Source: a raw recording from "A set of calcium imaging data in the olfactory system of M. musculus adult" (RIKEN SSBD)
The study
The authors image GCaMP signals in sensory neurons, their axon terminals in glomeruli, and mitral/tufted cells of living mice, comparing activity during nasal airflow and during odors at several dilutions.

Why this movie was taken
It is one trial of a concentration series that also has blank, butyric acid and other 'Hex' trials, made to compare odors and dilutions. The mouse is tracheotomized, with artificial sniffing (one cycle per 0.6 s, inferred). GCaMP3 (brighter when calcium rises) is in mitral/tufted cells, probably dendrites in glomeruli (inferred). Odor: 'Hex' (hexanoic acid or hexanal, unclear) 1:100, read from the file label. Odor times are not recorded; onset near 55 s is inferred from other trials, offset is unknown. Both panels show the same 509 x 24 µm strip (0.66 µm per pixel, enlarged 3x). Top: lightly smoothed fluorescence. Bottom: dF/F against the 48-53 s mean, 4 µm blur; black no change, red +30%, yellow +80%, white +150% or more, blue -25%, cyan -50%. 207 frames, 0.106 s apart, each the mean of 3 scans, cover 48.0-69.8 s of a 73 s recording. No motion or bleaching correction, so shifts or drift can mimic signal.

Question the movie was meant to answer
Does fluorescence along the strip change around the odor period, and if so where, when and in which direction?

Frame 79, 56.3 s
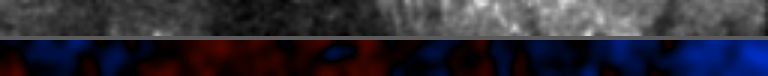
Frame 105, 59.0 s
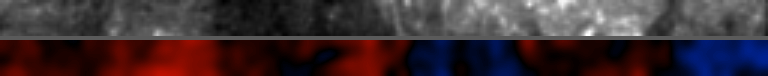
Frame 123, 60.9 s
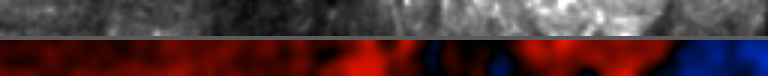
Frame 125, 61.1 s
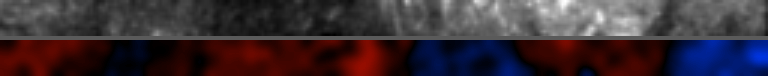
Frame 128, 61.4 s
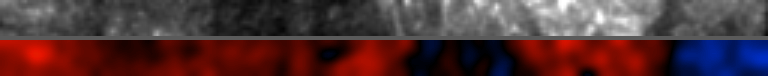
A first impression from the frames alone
Tuft calcium and the airflow beat are lost together for about 8-9 s. Seen: after a crest at 55.1-55.2 s the patch falls to about 11% below baseline. Its swing per sniff drops from about 5% to under 1% while neighbours keep pulsing, and the beat reappears from about 63.5 s. Inference: losing the beat as well as the mean suggests that airflow-driven input itself is blocked, either in sensory neurons (odor antagonism or reduced mechanical response) or by strong presynaptic inhibition, and not only a subtractive shift. Its persistence about 2 s past the probable odor end suggests slow recovery or lingering odor.

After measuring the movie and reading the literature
Odor silences one glomerulus and its sniff beat
In one patch of a mouse's smell centre, odor lowers the calcium signal and nearly wipes out its airflow rhythm for several seconds in all four odor trials examined but not in the one blank, while other patches kept beating in the main trial; why the input or the cells fall quiet is untested.

What cannot be settled comes first. The movie shows output-cell calcium only, so the cause of the silence, including the first reader's blocked input, is untested. A glutamate sensor or sensory-axon GCaMP in this patch, blockers, and repeated blanks would be needed.

What is seen: before odor, the patch beyond the dark gap pulses with each artificial sniff, nearly opposite in phase to patch B. In Hex 1:100 its last crest is at 55.08 s; it reaches a floor by 56.24 s and stays there until about 63 s. Its beat falls from 9.6% to about 1.3% while patches B, C, D and E keep beating. In 4 of 4 odor trials the beat falls to 0.03-0.09 of its early size in some 4.5 s window; in the one blank it never falls below 0.95. With butyric acid the loss follows about two cycles of excitation or spared beat. Motion, focus and drift do not explain it.

On interpretation, in 3 of 4 odor trials the plateau lies below every pre-odor trough. Cells held below spike threshold would lose tonic and rhythmic calcium together, so the reader's step to blocked input is not required. Two measurements go against leaning on this too hard. In Hex 1:8100 the beat nearly vanishes although the mean is not below the lowest trough. And in other patches, 10 of 16 below-trough windows kept 0.21-0.84 of their beat. Beat loss in this patch is thus stronger than the mean drop alone predicts, which leaves reduced drive, from sensory neurons or by presynaptic inhibition, a live option. PMC8059884 supports reduced drive in general: suppressed tuft calcium nearly always came with suppressed glutamate.

In both Hex trials, but neither butyric trial, a small beat of opposite phase remains and walks back. Scattered light from neighbour D is not excluded. Regressing D out removes most of it, but D's off-response predicts a rise in this patch (+6.3%, +8.8%) that is not seen (-2.2%, -2.7%).

Could processing have produced it? Each frame averages 3 scans, 0.106 s apart, about 5.7 frames per sniff; this blurs all patches alike, and neighbours beat in the same frames, so averaging cannot remove one patch's beat. The gray display is gamma-coded and lightly smoothed, with unknown offset; this scales dF/F about twofold but not the before/during ratios. The excerpt 48.0-69.8 s of 73 s includes onset and recovery. The strip is a single plane, 24 um wide, so neurons outside it are unseen.

Odor suppression of mitral/tufted cells is known. What is left as new is its near-complete loss of the clean-air beat in one patch, one mouse, one trial per condition. The likely source paper was not opened and may plot these traces.

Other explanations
1. Focus loss or motion: <3%. Shift 0.05 px or less, edge contrast and D texture stable, tied to odor in 4 of 4 trials.
2. Airflow failure: excluded in the main trial, neighbours beat in the same frames.
3. Bleaching or drift: excluded in the main trial, full recovery.
4. Odor inhibition of sensory neurons: open, about 30%. For: beat loss exceeds what the mean drop predicts in other patches. Against: two odors do it, and Bua 1:300 first excites the patch.
5. Presynaptic or external-tufted inhibition of glutamate release: open, about 30%. For: same as 4, and broad tuning. Against: no direct evidence here.
6. Postsynaptic subtractive inhibition with threshold: open, about 35%. For: below-trough plateau in 3 of 4 trials. Against: Hex 1:8100, and 10 of 16 below-trough windows elsewhere keep a beat; no strongly excited neighbour in the strip in the Hex trials.
7. Residual beat as scattered light from D: not excluded. For: same phase as D and the gap; regressing out D lowers it from 1.25 to 0.32% (Hex 1:100) and 3.09 to 1.24% (Hex 1:8100). Against: the same coefficients predict a P rise of +6.3% and +8.8% during D's off-response, and -2.2% and -2.7% are seen. The regression is itself weak, since it also cuts the real beat in the blank from 6.08 to 1.96%.

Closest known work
Nearest opened: PMC8059884 (passages read). Dual glutamate and calcium imaging of mitral/tufted tufts; suppressive calcium nearly always accompanied by suppressed glutamate; suppressive calcium components in 21% of glomerulus-odor pairs in awake mice. Same: odor pushes tuft calcium below baseline. Left as new: in one patch, near-complete loss of the clean-air beat with it, in 4 of 4 odor trials.
PMC6597857 (passages read): artificial inhalation at 0.25 Hz, suppression by odor or by clean air; no such beat loss in passages read.
PMC12506969 (passages read): summarizes Iwata 2017, airflow oscillations in mitral/tufted cells with phase shifted by odor; nearest to the phase shift.
PMC11908152 (passages read): suppression across concentration in mitral/tufted glomeruli.
PMC13116878 (passages read): basal activity partly airflow-driven, allowing graded decreases.
PMC7335155 (passages read): antagonism for odor mixtures in sensory neurons.
PMC3610170 (passages read): sniff-locked mitral/tufted signals.

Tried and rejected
Generality claim 'any silenced tuft loses its beat': 6 of 16 below-trough windows outside P, dropped. Floor explanation for all odor trials: 3 of 4, narrowed. Constant bleed from D for the residual beat: slope 0.015-0.222 between trials and wrong prediction at D's off-response, but removal by regression shrinks it; undecided. Colour-panel inversion kept only as a check (r 1.00). Envelope threshold times at record ends are filter edge effects, unused. Whole-strip registration gave a false 31 px in Bua 1:300 during excitation, edge window used; Bua 1:2700 whole-strip shift up to 0.5 px. Ten literature searches; Iwata 2017 and Inagaki 2020 texts not reached.

